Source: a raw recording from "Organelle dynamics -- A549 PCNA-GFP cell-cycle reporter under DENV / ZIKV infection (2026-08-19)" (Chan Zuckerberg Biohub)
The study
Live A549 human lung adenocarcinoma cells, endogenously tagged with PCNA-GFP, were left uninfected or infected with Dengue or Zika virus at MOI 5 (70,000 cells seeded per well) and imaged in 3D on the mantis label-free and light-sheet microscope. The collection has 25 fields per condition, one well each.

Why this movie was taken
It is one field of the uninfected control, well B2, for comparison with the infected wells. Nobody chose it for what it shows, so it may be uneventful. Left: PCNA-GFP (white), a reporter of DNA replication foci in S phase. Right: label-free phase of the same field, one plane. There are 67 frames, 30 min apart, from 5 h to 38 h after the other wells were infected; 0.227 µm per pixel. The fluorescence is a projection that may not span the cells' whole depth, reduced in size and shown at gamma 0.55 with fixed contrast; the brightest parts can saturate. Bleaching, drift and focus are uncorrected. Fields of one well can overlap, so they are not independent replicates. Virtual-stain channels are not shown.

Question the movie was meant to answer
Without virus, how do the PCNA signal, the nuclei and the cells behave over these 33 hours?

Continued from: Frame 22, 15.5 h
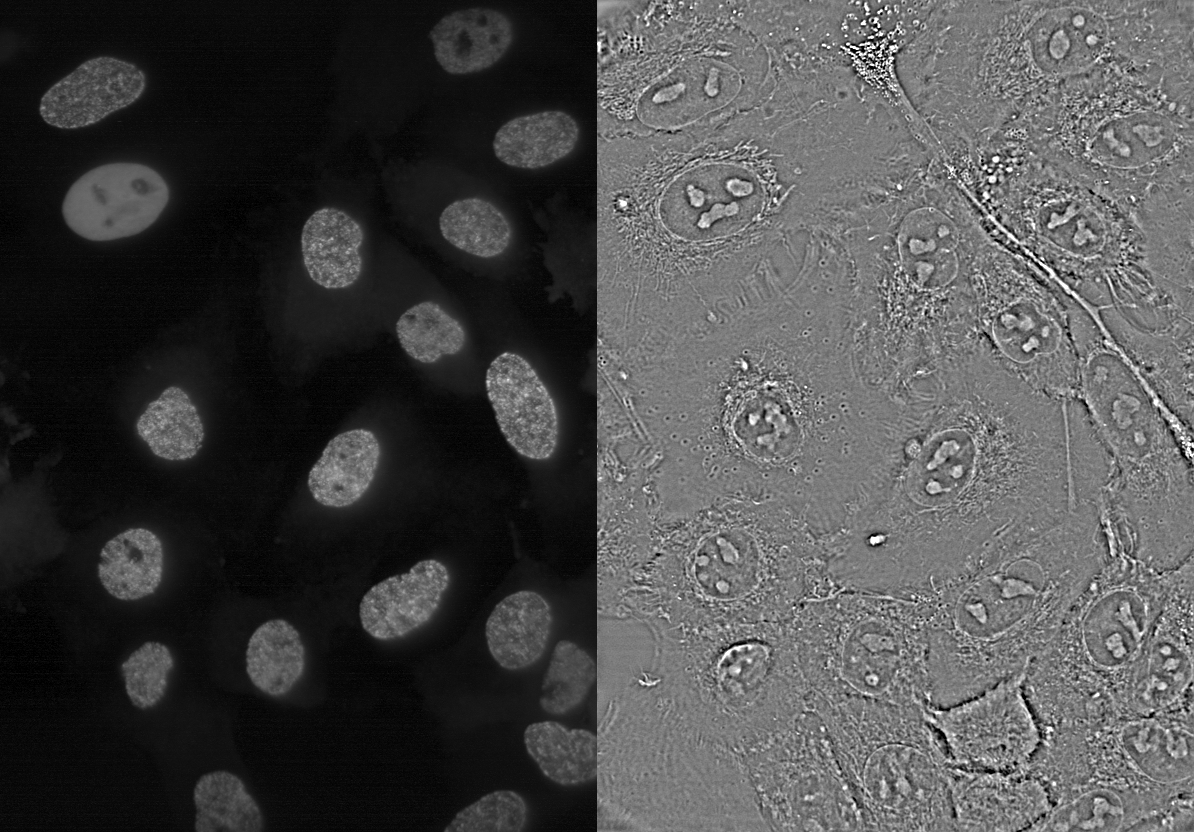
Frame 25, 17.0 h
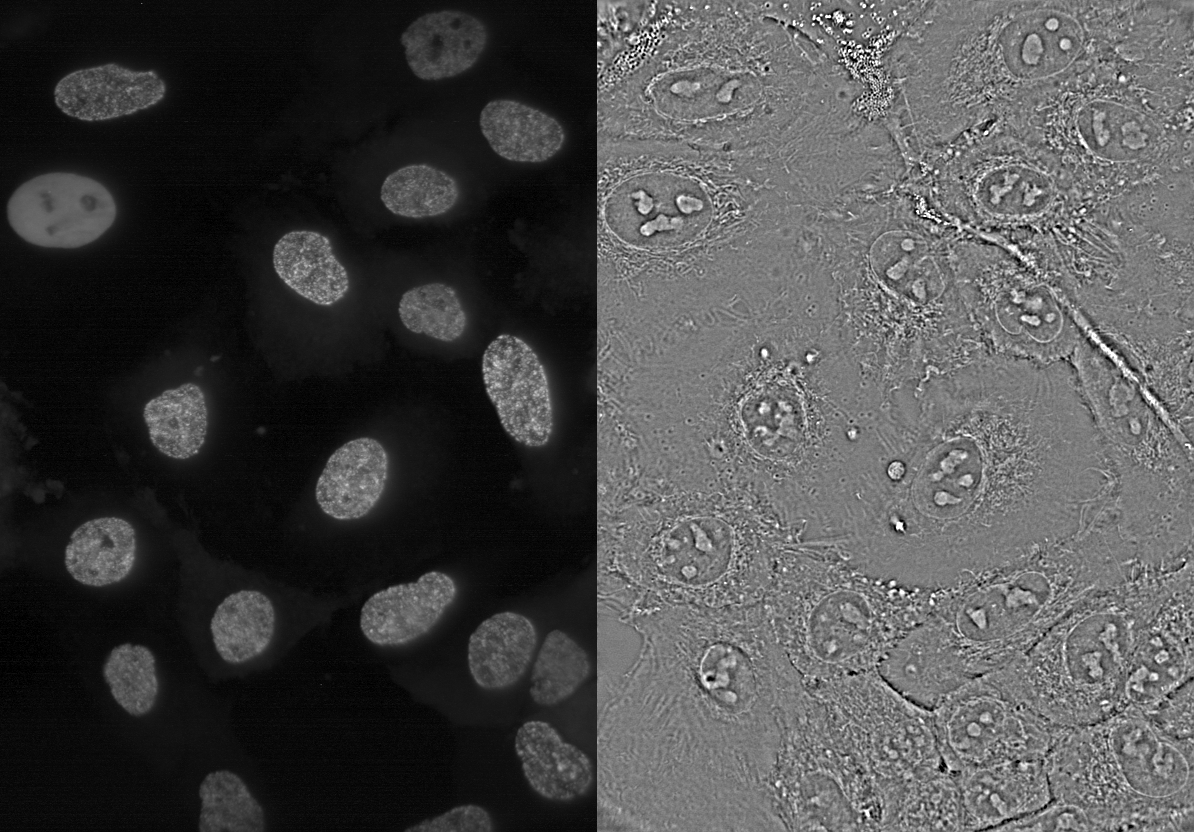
A second cell without visible PCNA-GFP divides beside the first, strengthening the case for an unlabelled or weakly tagged subpopulation. Its nucleoli are visible at 15.5 h. By 16.0 h this left-hand neighbour has probably pulled in its margins around a grainy interior, and by 16.5 h a furrow pinches it into two rounded halves, so mitosis takes about an hour or less. The pair may be related cells from one unlabelled clone. Daughters of the first division have flattened, with nucleoli back already by 16.0 h, half an hour after their cleft was seen; by 17.0 h the second pair is flattening too.

The large oval cell crawls to the left edge with PCNA still smooth, so its G2 has lasted at least 4 h, far longer than the earlier divider's; a delay or arrest is possible. The kidney-shaped upper central and triangular left nuclei gain sharper, brighter foci, many along the rim, consistent with replication moving toward peripheral heterochromatin. No PCNA-labelled cell visibly finishes S or divides.

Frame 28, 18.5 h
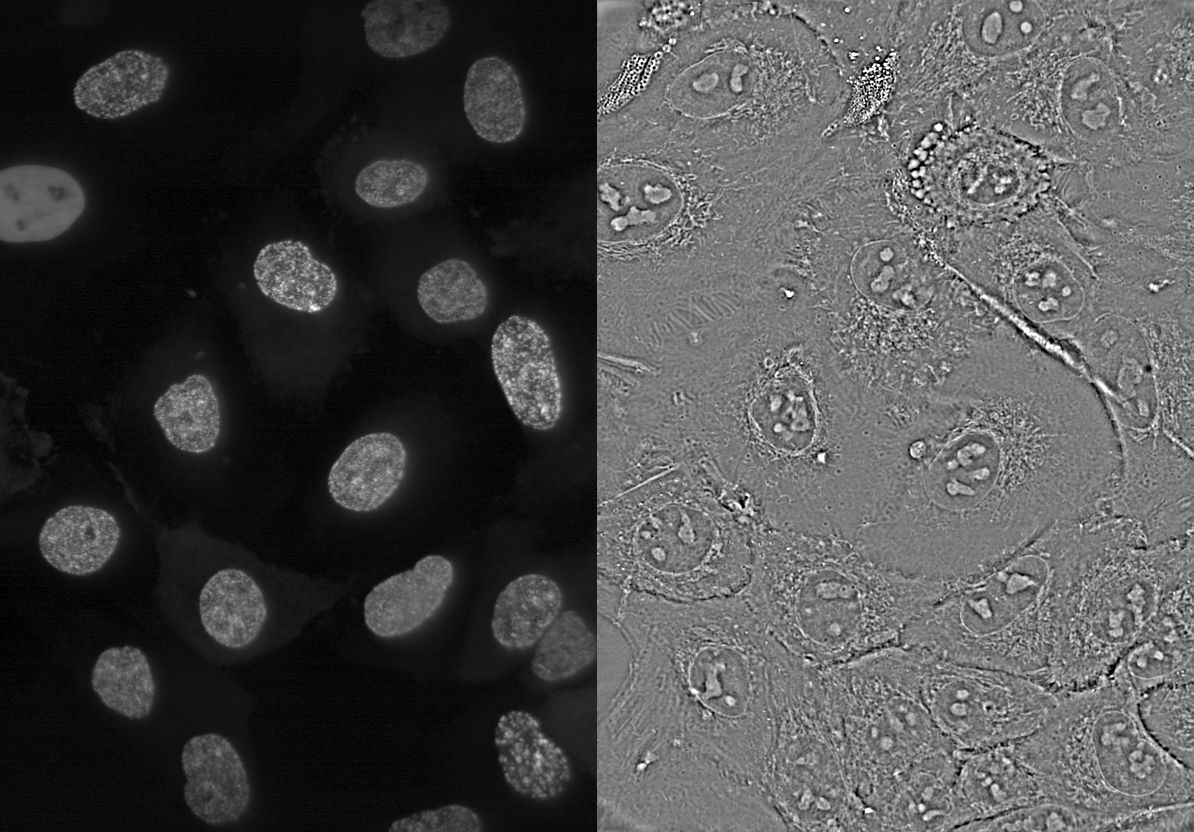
Several cells move deeper into S phase. Over this interval the kidney-shaped upper central, large right-hand oval and lower right nuclei resolve their crowded PCNA into brighter, better separated foci. Clusters form at the lower edge of the first and the lower end of the second by about 18.0 h. Early replicons are probably finishing while forks collect in later-replicating chromatin, as in the first large oval nucleus. The upper left nucleus shows a similar, sparser pattern along its rim.

The lobed lower central nucleus instead loses focal contrast, becoming nearly smooth with fine specks by 18.5 h. It may be finishing S, about 10 h after entry, though a focus shift or a return to finer foci is possible; this weakens my earlier mid-S reading.

The large oval cell is still smooth, so its G2 exceeds 5.5 h as it leaves the field. The granule-rich cell contracts inside a ring of vesicles or blebs, but its nucleoli and textured PCNA persist, arguing against mitosis. No cell divides.

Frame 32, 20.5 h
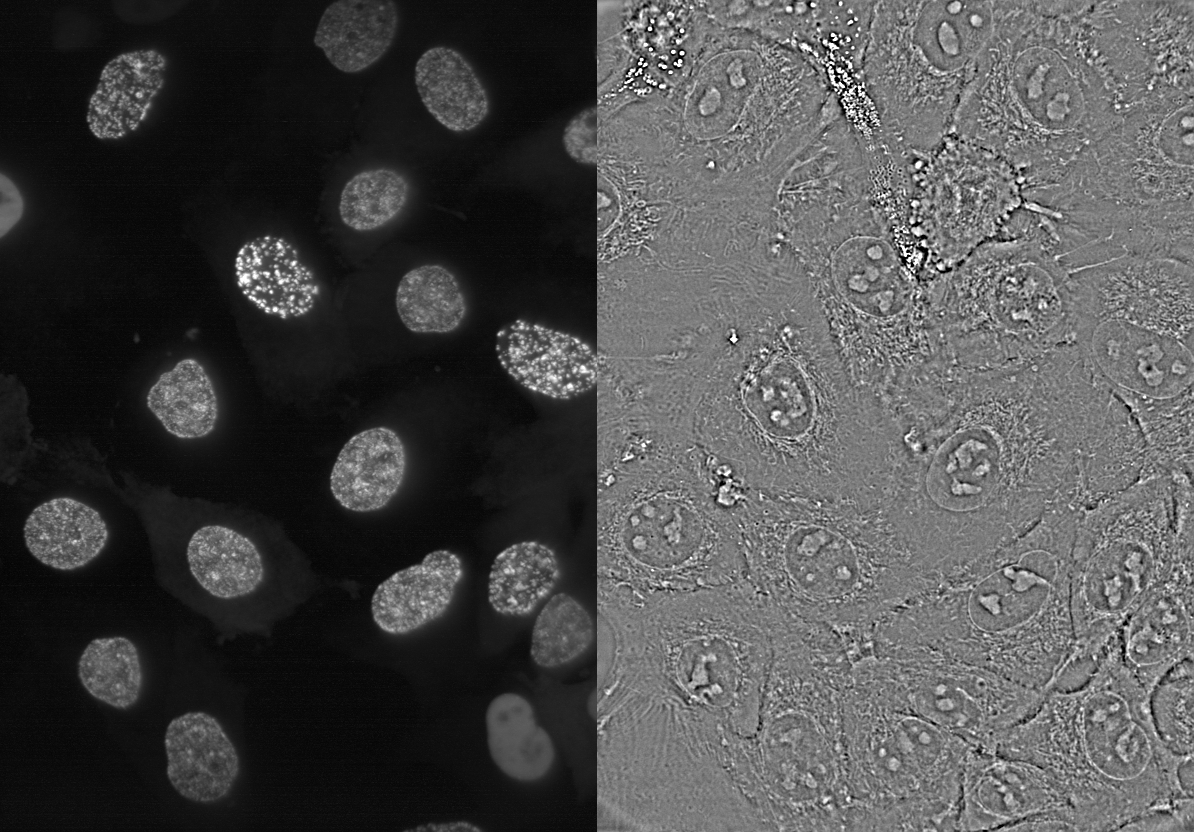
Replication completes in one cell while others move deeper into S phase. The lower right nucleus still carries coarse late-S foci at 19.0 h, but its PCNA is smooth by 19.5 h and stays so: its last forks have probably finished and released their clamps as it enters G2.

The kidney-shaped upper central nucleus resolves into separate, intense foci with dark gaps between 19.5 and 20.5 h, strongly suggesting late-S heterochromatin replication. The large right-hand oval nucleus and the upper left one follow less far. The lobed lower central nucleus regains clear foci from 19.5 h, many at its rim, so my suggestion that it was finishing S was wrong. It is still replicating about 12 h after entry, perhaps having passed between early and mid-S patterns.

The granule-rich cell contracts further, obscuring its nucleoli, but its textured nuclear PCNA argues against mitosis. Beside it, a long process retracts by 20.0 h, leaving a granule-packed tip. No cell divides.

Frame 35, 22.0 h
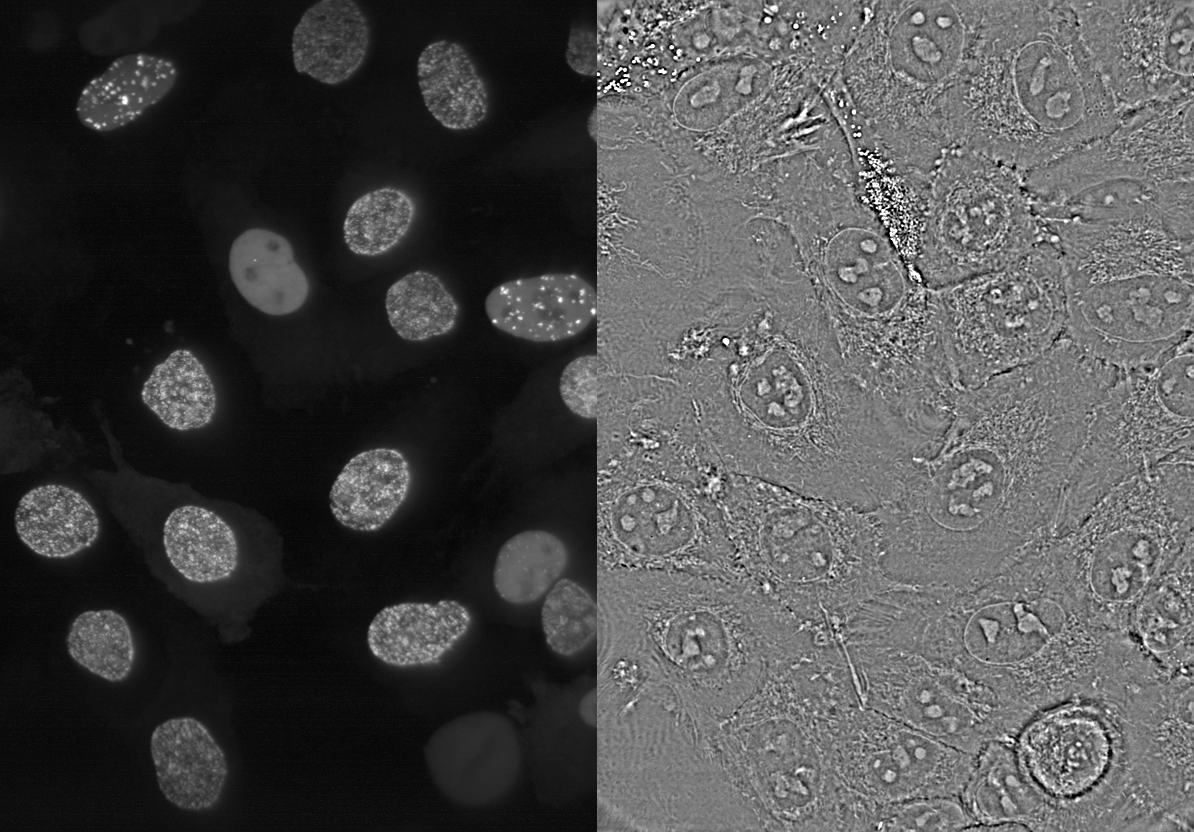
Late S phase ends in several cells, and one cell enters mitosis. The kidney-shaped upper central nucleus loses most of its bright foci between 20.5 and 21.0 h, and only a speck or so remains by 22.0 h. The nucleus on the lower right thins to separate foci by 21.5 h and is nearly smooth at 22.0 h. The large right-hand oval and upper left nuclei drop to sparse bright spots over the last half hour. In all four, the dark space between foci fills with even PCNA, so clamps released from finished forks probably return to the soluble pool. The collapse is quick, while a few last replicons linger.

All four were seen entering S between 5.5 and 7.5 h, so their S phases took about 14 to 17 h. That is long: HeLa cells followed with a PCNA probe average about 7 h (PMC3447815). Cell type may explain part of this, and slow replication under tagging or repeated illumination is possible.

The cell that left S by 19.5 h is round at 22.0 h, its PCNA dim and spread throughout, with a dark bar that is probably the metaphase plate. Its G2 lasted about 2 to 2.5 h, close to the first divider's, which makes the departed oval cell's G2 look unusually long.

The granule-rich cell flattens and its nucleoli reappear, confirming that its contraction was not mitosis.

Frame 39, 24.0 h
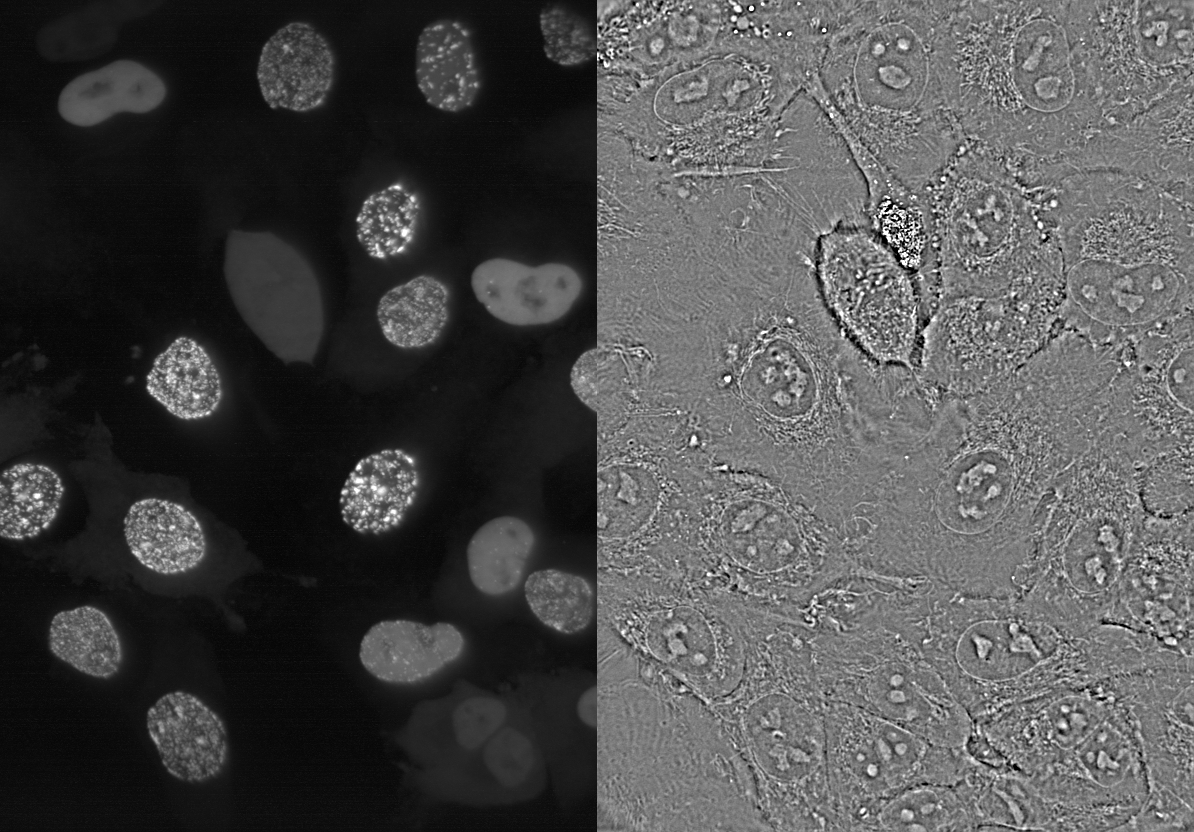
One mitosis ends without lasting separation, another begins, and more cells reach late S phase. The cell that rounded at lower right has split into two rounded halves by 22.5 h. PCNA is back in two nuclei by 23.0 h and nucleoli show by 23.5 h. By then one continuous outline of cytoplasmic PCNA encloses both nuclei, which lie side by side with no boundary between them. The furrow has probably regressed, leaving a binucleate cell, although an unresolved membrane remains possible.

The kidney-shaped upper central cell follows: its PCNA is nuclear and smooth at 23.5 h but spread dimly through a contracting, still angular cell at 24.0 h, consistent with envelope breakdown. G2 lasted roughly 2 to 3 h, depending on whether the last specks count as S.

The large right-hand and upper left nuclei lose nearly all late foci by 22.5 h, although specks linger in the first. The central oval and granule-rich cell's nuclei now concentrate PCNA into intense, separated foci, probably late-replicating heterochromatin. The lobed lower central nucleus fades to fine specks from 23.0 h; it may be finishing S, but it regained foci after a similar fade.

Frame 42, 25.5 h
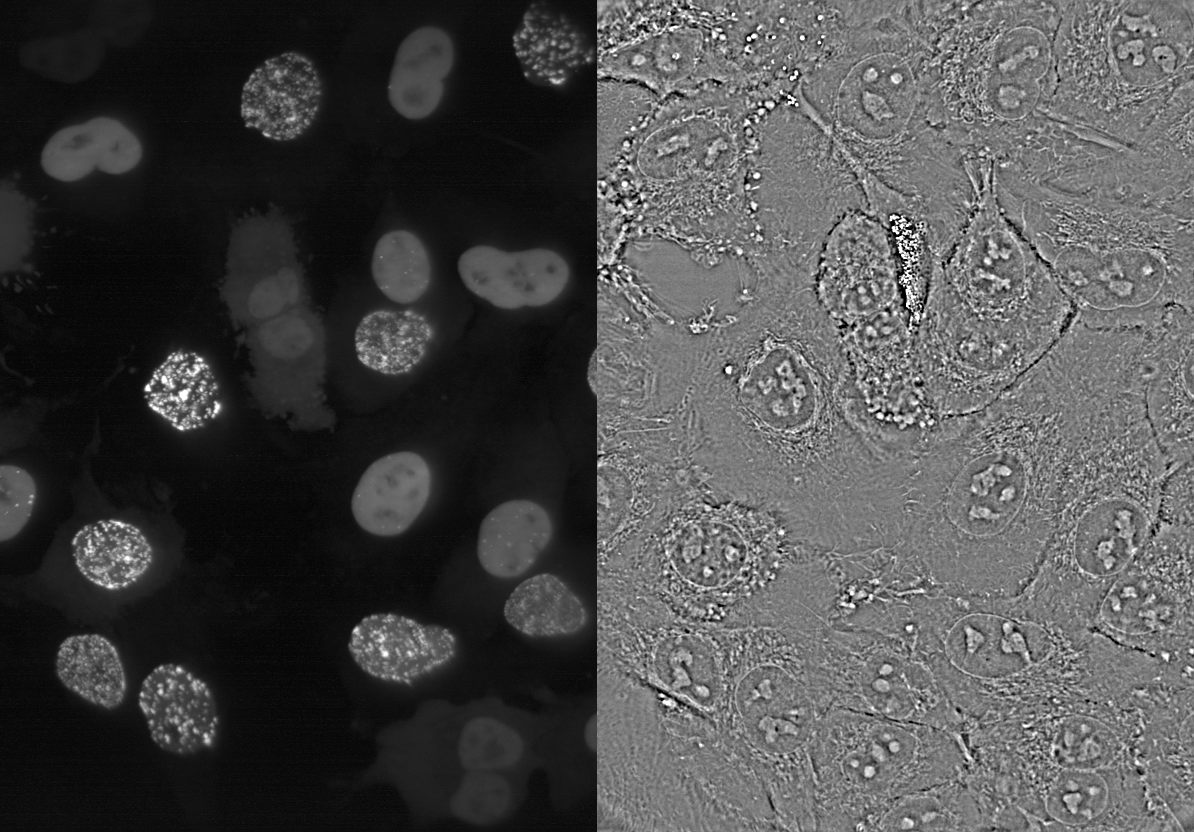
The upper central cell completes chromosome segregation and starts rebuilding two interphase cells. At 24.5 h two dark bars cross its dispersed PCNA, probably separated anaphase chromatids excluding the soluble clamp, while both poles bleb. By 25.0 h it has split in two and each half already holds a nucleus enriched in PCNA, so import recovers within half an hour. The upper nucleus forms with two lobes, perhaps because some chromosomes were late to join the main mass.

Four more cells finish bulk replication. The upper right nucleus is smooth by 24.5 h, the central oval and granule-rich cell's nuclei keep only specks by 25.0 h, and the left-edge nucleus follows at 25.5 h. Their S phases took about 13.5 to 19 h. The triangular left nucleus gathers coarser late-S foci.

The lobed lower central nucleus was not finishing S: coarse foci return by 25.0 h, roughly 17 h after entry. That length is within its neighbours' range; the repeated fading of its foci is what sets it apart, so replication may have slowed or paused.

The upper left and right-hand nuclei have stayed essentially smooth for about 3 h without dividing, so a 2 h G2 is not general, and the departed oval cell looks less exceptional than I suggested.

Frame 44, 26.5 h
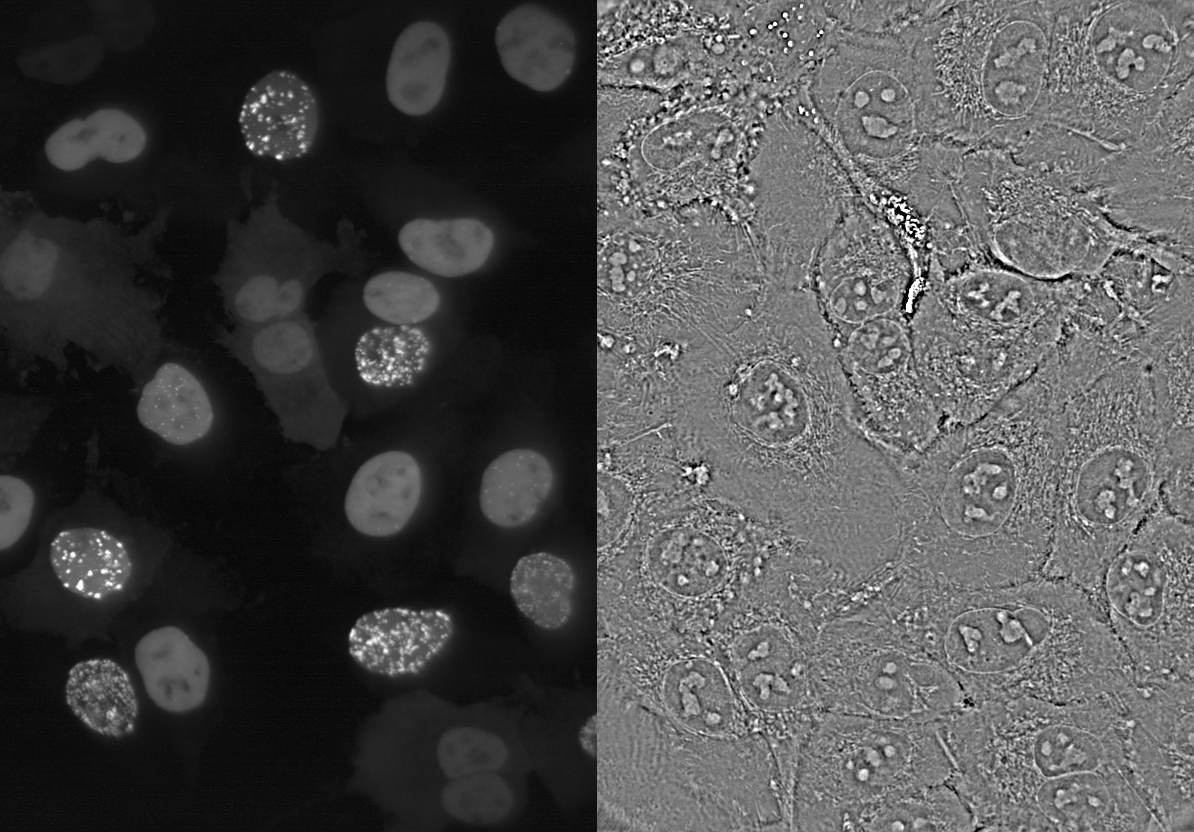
Bulk replication ends in three more cells, again abruptly. The upper right corner and lower left nuclei are full of foci at 25.5 h but smooth by 26.0 h. The triangular left nucleus keeps intense late-S foci until 26.0 h, then at 26.5 h has only scattered specks on even PCNA. Clamps from finished forks probably rejoin the soluble pool while a few last replicons linger.

The left-hand, upper central and right-central replicating nuclei resolve into brighter, better separated foci, suggesting later S. The lobed lower central nucleus is still replicating.

The upper central daughters flatten with clear nucleoli, but still share a close outline, so their separation is uncertain. Another cell with dim, partly cytoplasmic PCNA spreads in from the left, perhaps after an unseen division.

The smooth right-hand cell moves toward the field centre. Its nucleoli are less distinct in phase, perhaps from prophase or leaving the imaged plane, but PCNA remains nuclear, so its envelope is probably intact. No cell divides.

